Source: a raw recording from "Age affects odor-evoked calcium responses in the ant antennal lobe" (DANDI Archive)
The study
The authors image odour-evoked calcium in the antennal lobe of living clonal raider ants (Ooceraea biroi), asking whether odour coding differs between young, nurse-like workers (about two weeks old) and older, forager-like workers (about two months old). Five general odorants, two alarm pheromones or paraffin oil solvent were given; odours at 3% or 48%.

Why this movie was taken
It is one recording of many, from a 15-day-old worker given 3% ethylpyrazine, a general odorant, triggered from 2.4 to 7.4 s. GCaMP6s reports calcium in Orco-positive olfactory sensory axons in the glomeruli. Right antennal lobe; up lateral, right anterior (the picture may be rotated or mirrored). Two-photon, 40 volumes 1.21 s apart, 0 to 47.18 s; 0.385 µm per pixel. Top row: mean of 4 planes 25-70 µm deep; bottom row: mean of 4 planes 85-130 µm deep. Left: fluorescence, contrast set per row. Right: dF/F against the first 3 volumes (dark grey none, brighter a rise, black a fall). Only 8 of 33 planes are used, so other glomeruli are missed. Planes are aligned in x and y only: depth shifts can cause flicker or mottling, and bleaching slow dimming.

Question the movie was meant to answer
Does calcium in the glomeruli change around the odour stimulus and, if so, where, when and for how long?

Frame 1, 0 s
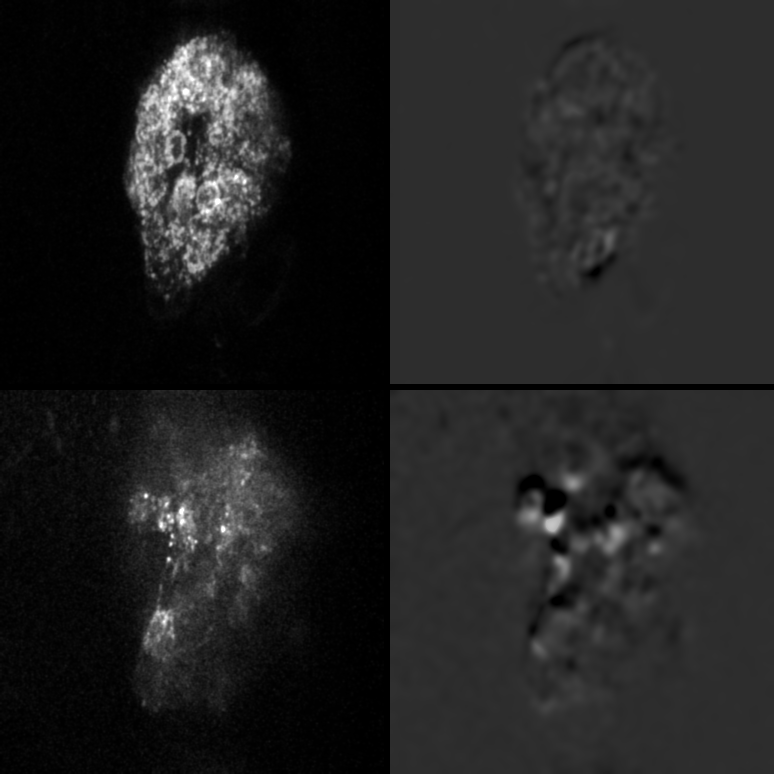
This is the right antennal lobe, the first olfactory relay in the ant's brain, at rest before the odour. Sensory neurons in the antenna send axons here, and in insects those sharing a receptor generally converge on one glomerulus; clonal raider ants have about 500. An odorant opens receptor-Orco channels, spikes travel down the antennal nerve, and calcium enters the axon terminals, where GCaMP6s brightens. The signal therefore reports sensory input; the projection neurons and local interneurons that process it are unlabelled. Ethylpyrazine will test which glomeruli this young worker's receptors recruit, and for how long.

Resting GCaMP6s already outlines the anatomy. In the superficial planes, axon terminals pack the lobe with glomeruli, several bright-rimmed because terminals are probably denser in their outer shell, around a dark core that is probably unlabelled neuropil or tracts. Deeper, labelling is sparser: bright puncta and a thin strand, probably an axon bundle, lead to a discrete glomerulus.

No glomerulus shows a convincing calcium rise. The strong deep dF/F patches pair gains with losses along bright structures, as tissue displacement would produce, and this volume itself belongs to the baseline. A real response should fill a glomerulus without a matching loss beside it.

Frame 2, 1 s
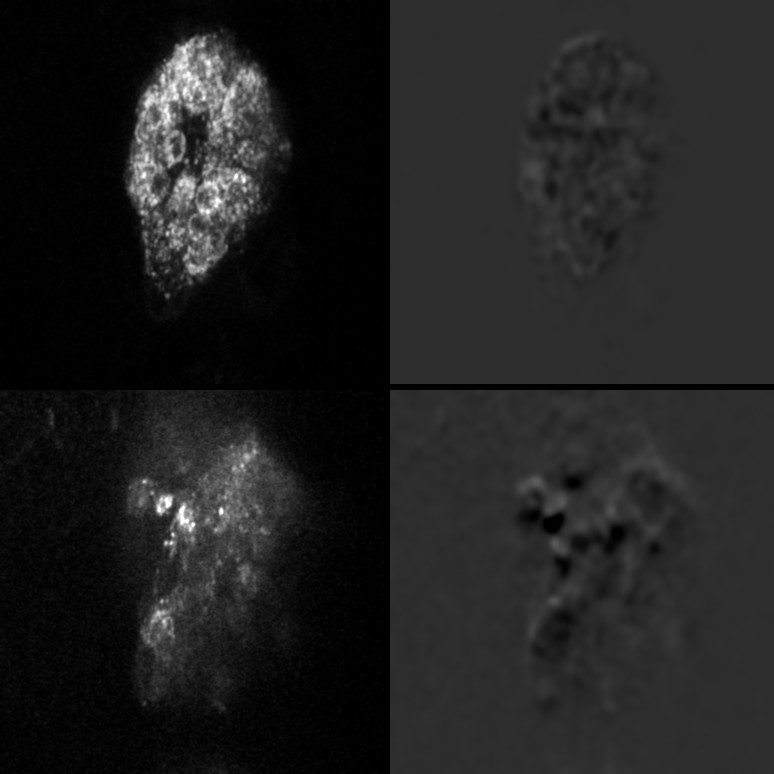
The antennal lobe is still at rest, about a second before the odour is triggered, and no glomerulus shows a calcium rise that could be called sensory input. What changes is probably the position of the tissue. In the deep planes, the axon terminals that gained signal in the first volume now mostly show a loss, and the other way round, along the same bright clusters and the edge of the lobe. The discrete deep glomerulus now shows a clearer rim around a dimmer core, and several superficial glomeruli also look more ring-like, as expected if the planes now cut them at a different depth.

Haemolymph pumping or muscle contraction in the living ant could cause such movement, though this recording cannot identify the source. Part of the sign reversal is built in, because both volumes contribute to the baseline. Some spontaneous firing of the sensory neurons could be hidden beneath it, so weak or brief deep signals will need caution once the odour arrives.

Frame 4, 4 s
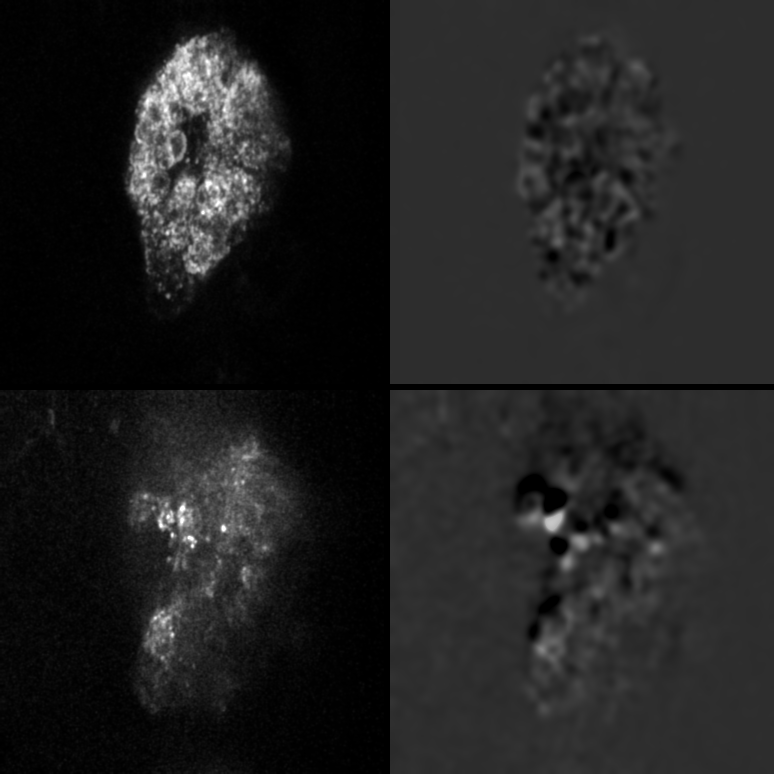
About 1.2 s after the trigger, the sensory axons still show no calcium rise that can be separated from tissue movement, even though this is the first volume outside the baseline. The lobe stayed quiet through the 2 s volume, then shifted abruptly. In the deep planes, the bright axon clusters now pair strong gains with equally strong losses. These planes have returned to almost the arrangement they held at 0 s, so much of the pairing marks how different the 1 and 2 s volumes were. Superficially, gains and losses alternate on a scale finer than a glomerulus, and some rimmed glomeruli now look filled with puncta, as expected if the planes cut them at another depth.

The discrete deep glomerulus gains signal in its interior but loses it along one edge, so displacement is the likelier explanation, though a weak response could be hidden there. The ant may have moved in reaction to the odour or airflow, but an equally large deep shift came between 0 and 1 s, before the trigger, so movement here needs no odour. Odour may also have only just reached the antenna, so a later response remains possible.

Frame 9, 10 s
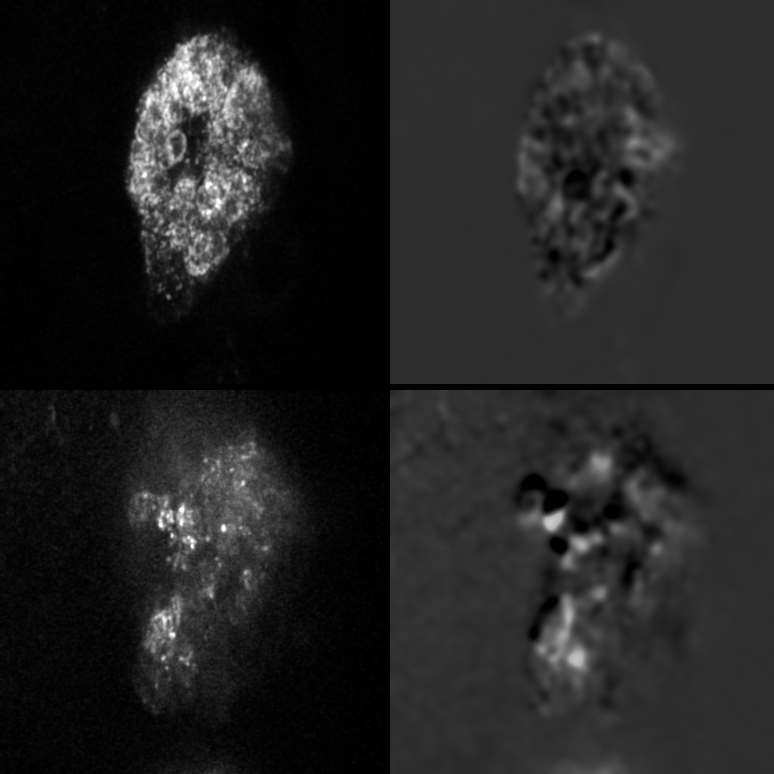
Sensory axons at the anterior margin of the superficial lobe have probably begun to respond to the odour. Their GCaMP6s signal lifts at about 5 s, is clear by 6 s while the trigger is still on, and climbs smoothly to about 30% in its brightest part by 8-10 s. The rest of the superficial lobe stays close to its baseline mean, and the tissue barely moves over these volumes. A local rise without a matching loss is what calcium entering the terminals of one or a few glomeruli should look like. It is still present over 2 s after the trigger ended, so lingering odour, sustained firing or slow GCaMP6s decay must be involved. A small persistent displacement is not yet excluded.

The deep gains are harder to read. The paired gains and losses along the axon clusters barely change after 4 s, so the deep tissue is staying near its 0 s and 4 s arrangement. The discrete deep glomerulus strengthens from about 5-6 s, and a patch beside it and another across the lobe follow by 8 s. However, new puncta sharpen there, the glomerulus keeps a loss along its edge, and signal rises outside the lobe, all pointing to drift in depth.

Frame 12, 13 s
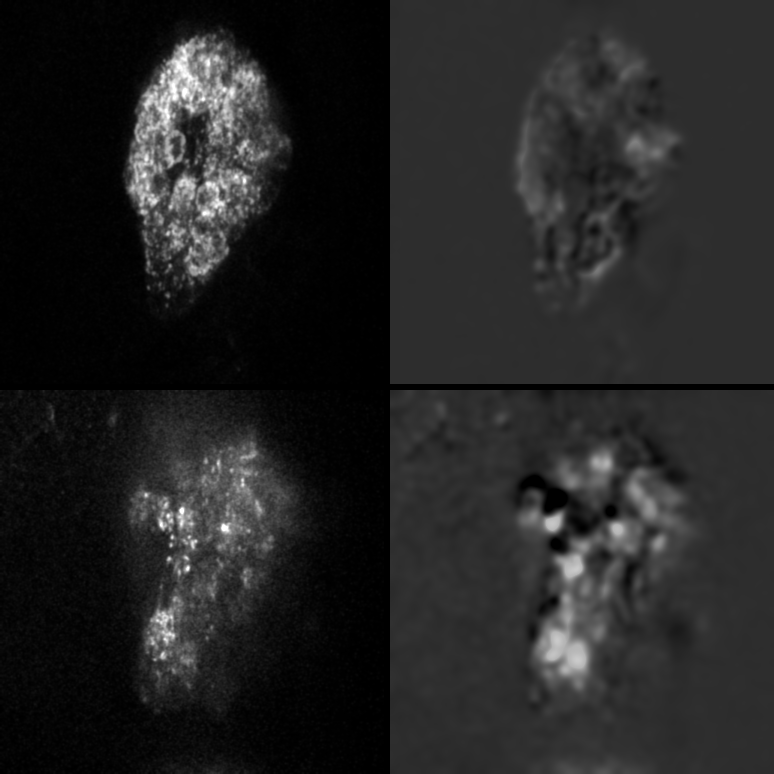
The anterior marginal axons keep their calcium signal after the odour while the lobe moves around them. Their brightest part holds at about 35%, nearly 6 s after the trigger ended. Meanwhile the superficial mottling fades and the rest of the superficial lobe returns towards its baseline arrangement. A gain caused by displacement should have faded as well, so prolonged sensory firing, lingering odour or slow calcium clearance now explains it better.

The deep tissue has probably moved again, and this, rather than fresh odour input, best explains most of the new deep signal. Little changes there until about 11 s. Then, 4-6 s after the trigger ended, gains spread through the discrete deep glomerulus and up the strand towards the bright axon clusters, where new puncta come into view. The loss along that glomerulus's edge shrinks at the same time and glomerular outlines change. Delayed or lingering sensory firing could still contribute to this deep rise, but it began after the stimulus and shows no decline.

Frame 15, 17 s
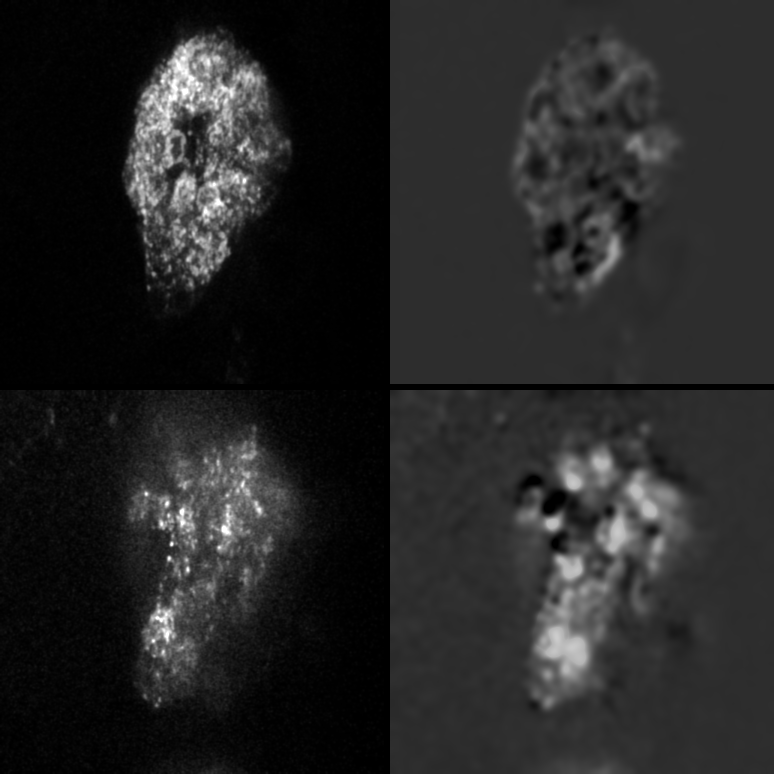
The anterior marginal axons now give the clearest sign of odour-driven calcium. At 16 s the rest of the superficial lobe has come back almost exactly to its baseline arrangement and brightness, yet these terminals are at their strongest, about 40% above rest, more than 8 s after the trigger ended. Displacement cannot easily explain a gain that peaks when the surrounding tissue is in place. At 17 s the gain is nearly unchanged, although superficial mottling returns and a rimmed glomerulus turns into a field of puncta. The persistence suggests prolonged firing, lingering odour or slow calcium clearance.

The deep gains follow movement more closely than they follow the odour. At 15-16 s, the discrete deep glomerulus and the patch beside it weaken, and some loss is visible along their edge. By 17 s both brighten again, while the deep patches across the lobe strengthen in the same volume as the superficial shift. The brief deep decline is therefore not a clean decay. Renewed sensory firing could contribute, but it would not explain the changed glomerular outlines.

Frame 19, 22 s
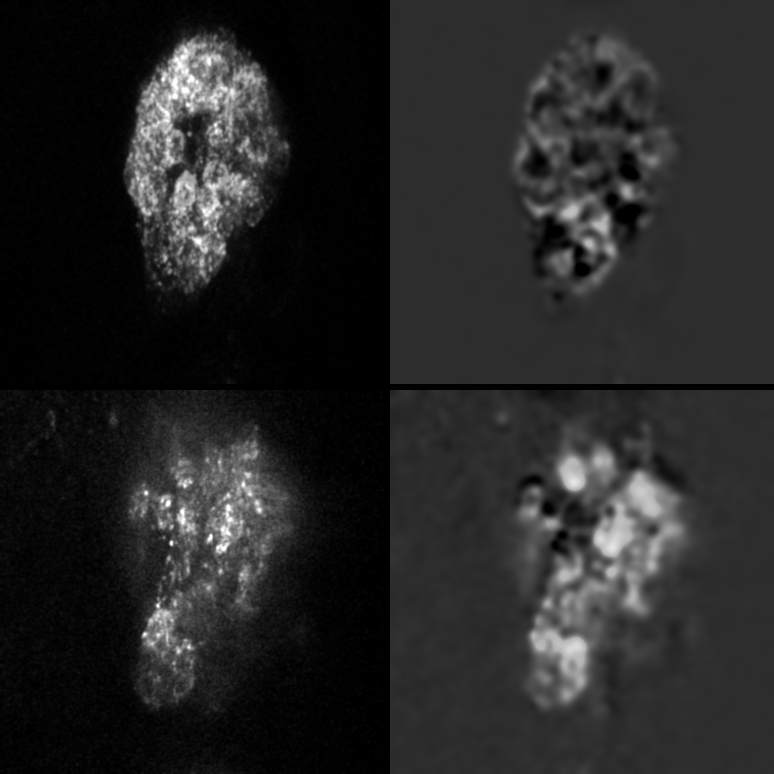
The lobe keeps shifting in depth, and no glomerulus shows a new calcium rise that can be separated from this movement, but the anterior marginal axons still hold their earlier gain. Superficial mottling surges at 18 s, nearly clears at 19 s, then returns strongly by 22 s. That final shift cuts different tissue: an oval glomerulus beside the dark core sharpens, the lobe's edge draws in, and the discrete deep glomerulus becomes a rounded compartment with a thin rim. Deep patches across the lobe brighten in the same volume, so a change of depth probably explains much of their gain, though sensory firing could add to it.

The marginal gain dips to about 30% at 18 s, then recovers to about 37% at 19 s, when the superficial planes again lie close to their baseline arrangement, 12 s after the trigger ended. The dip was therefore movement, and raised calcium persists beneath it. By 22 s the gain has halved within one volume. Because that fall coincides with the shift, it cannot be read as calcium clearing.

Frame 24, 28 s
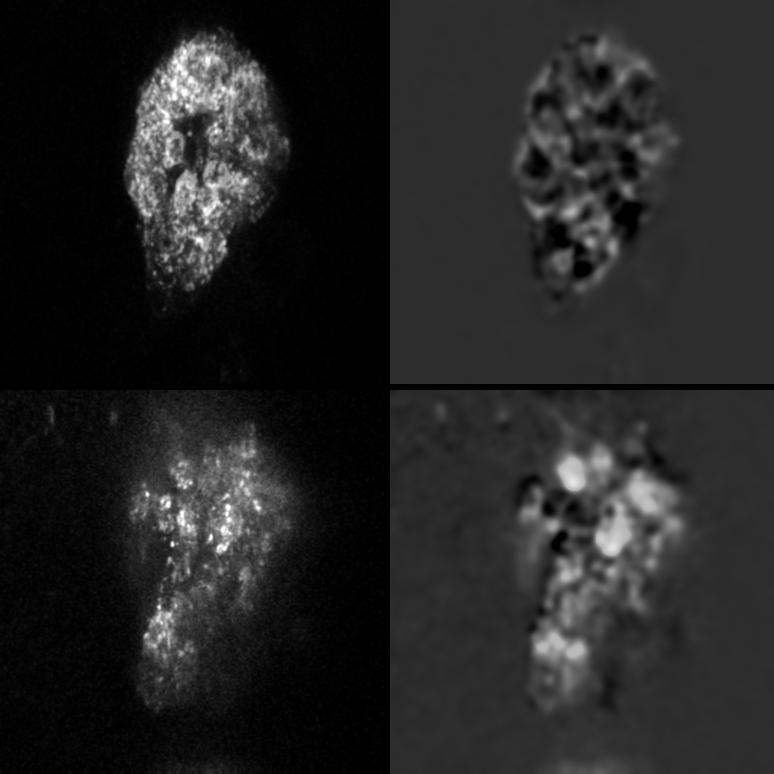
The lobe is probably settling after the 22 s shift. It makes one smaller change in depth or tilt by 24 s and then holds, and no glomerulus shows a fresh calcium rise. The discrete deep glomerulus loses part of its gain between 22 and 24 s, then changes little. The fall is uneven: the part farthest from the strand dims most, while the main body and a band nearest the strand stay raised. Calcium clearing from its axon terminals could contribute, but its outline also softens, a loss appears beside it, and faint signal comes and goes beyond the lobe, so a different slice through the tissue explains this better.

The compact deep patches across the lobe remain strong about 20 s after the trigger ended, while the gain-loss pairs beside them persist. That steadiness suits a lasting displacement better than a brief sensory response, though prolonged firing is not excluded. Superficially, the mottling stays largely fixed. The anterior marginal axons hold a gain of about 20-25%, so some odour-driven calcium probably remains there, although the lobe is now too far from its baseline arrangement to measure it cleanly.

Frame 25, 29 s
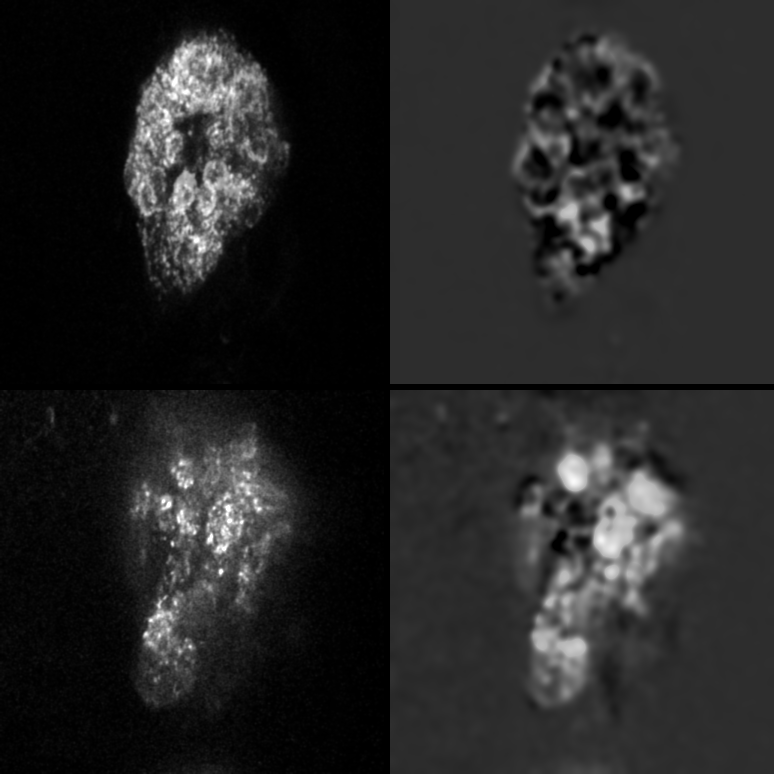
The lobe has probably shifted in depth again within a single volume, so the sensory axons give no sign of a new odour response about 22 s after the trigger ended. Both depths change together. In the superficial planes, several glomeruli beside the dark core regain crisp rims around dimmer centres, and the tapered end of the lobe narrows, its margin turning from gain to loss. In the deep planes, the discrete glomerulus refills and rounds up, while one patch across the lobe broadens into an oval compartment packed with bright axon puncta, as if the planes now cut more fully through that glomerulus.

This resembles the 22 s arrangement, so my suggestion at 28 s that the lobe was settling now looks wrong. The recovery of the discrete glomerulus also weakens calcium clearance as the reason it dimmed after 22 s. Spontaneous firing could add to the deep gains, but would not redraw the superficial glomeruli.

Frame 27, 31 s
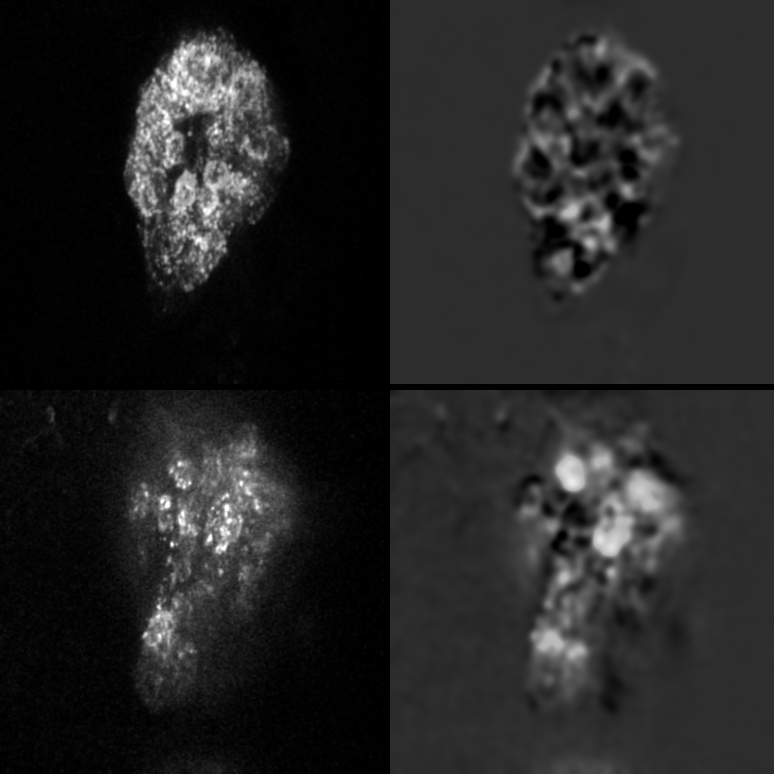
The lobe probably swings back towards the arrangement it held at 24-28 s, so the sensory axons again show changed sectioning rather than a separable calcium event. It stays almost still through 30 s, then shifts within one volume. The discrete deep glomerulus repeats its earlier partial loss: the part farthest from the strand dims and loses its clear rim, the band nearest the strand stays raised, and a loss returns beside it. Across the lobe, the oval glomerulus narrows and the puncta below it fade. In the same volume, the superficial glomeruli beside the dark core soften and the tapered end redraws its gains and losses.

Calcium clearance could contribute, but recurrence of the same uneven pattern favours the lobe moving between similar positions, perhaps as the ant pumps haemolymph or contracts muscles. The most compact deep patch keeps its gain through both arrangements; however, neither matches the baseline position, so that persistence does not establish sustained sensory input.

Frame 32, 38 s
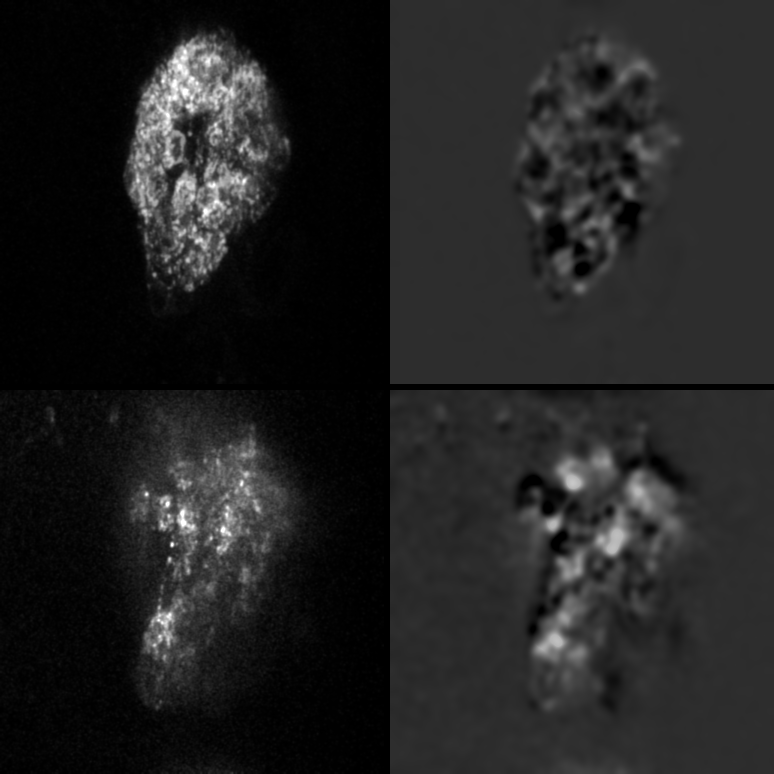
The lobe probably moves back part of the way towards its baseline depth, so the deep axon terminals lose signal without any clear sign that their calcium has fallen. The tissue holds almost still through 36 s, then changes at both depths within one volume. Superficially, the gain-loss mottling weakens sharply, glomeruli beside the dark core lose their crisp rims, and the tapered end lengthens. In the deep planes, the most compact patch and the oval glomerulus shrink and dim together, while losses deepen beside the axon clusters and along the edge of the strand.

Calcium clearance could contribute, but it would more likely dim the terminals gradually in place, without redrawing superficial glomeruli. The compact patch's earlier persistence therefore looks more like displacement than sustained sensory firing. The anterior marginal axons are different. The superficial lobe now closely matches its arrangement at 17-21 s, yet their gain is about 22% instead of about 35%, and the rest of the superficial lobe has dimmed by only 4-5%. Their calcium has therefore probably been clearing slowly, and 30 s after the trigger ended it has not quite returned to rest. Bleaching may account for a small part of the fall.

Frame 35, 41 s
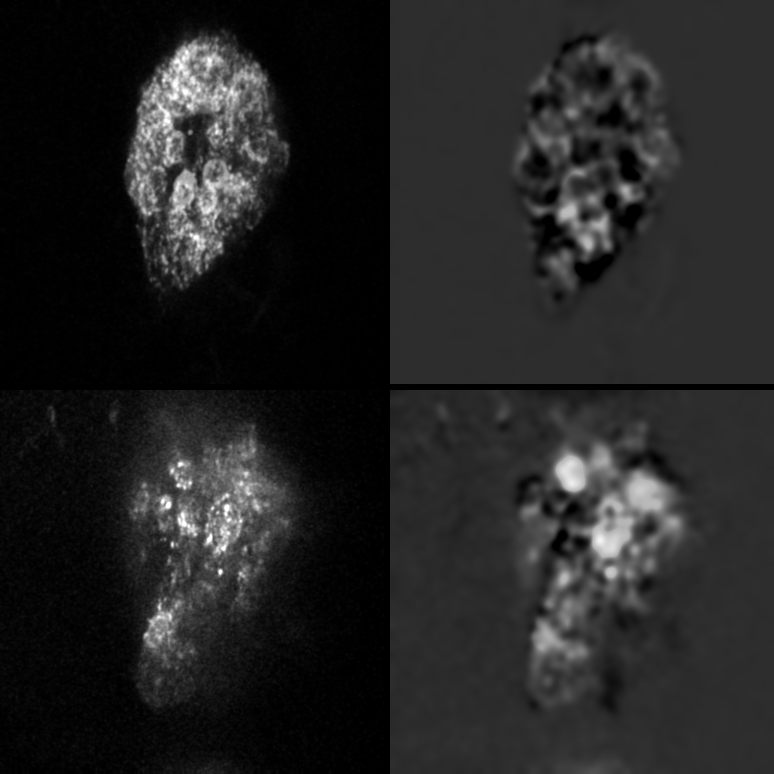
The lobe is probably moving away from its baseline depth again, so the partial return at 38 s was brief, and the sensory axons show no new odour response about 34 s after the trigger ended. By 39 s the deep planes have gone nearly all the way back to their 36 s arrangement, and the compact patch and the oval glomerulus regain much of their gain, with only a small superficial shift. At 40 s the compact patch dips slightly while the oval one holds. At 41 s both strengthen: the compact patch resolves into a small glomerulus with punctate terminals around a dimmer centre, and the oval one fills with puncta. In that same volume, several superficial glomeruli beside the dark core regain crisp rims, the tapered end shortens and its margin turns to loss.

This resembles 29 s, except that the discrete deep glomerulus does not refill: its gain stays mostly near the strand. Tilt or uneven deformation could explain that. Spontaneous firing confined to the other glomeruli could add to their gain, but would not redraw the superficial anatomy.

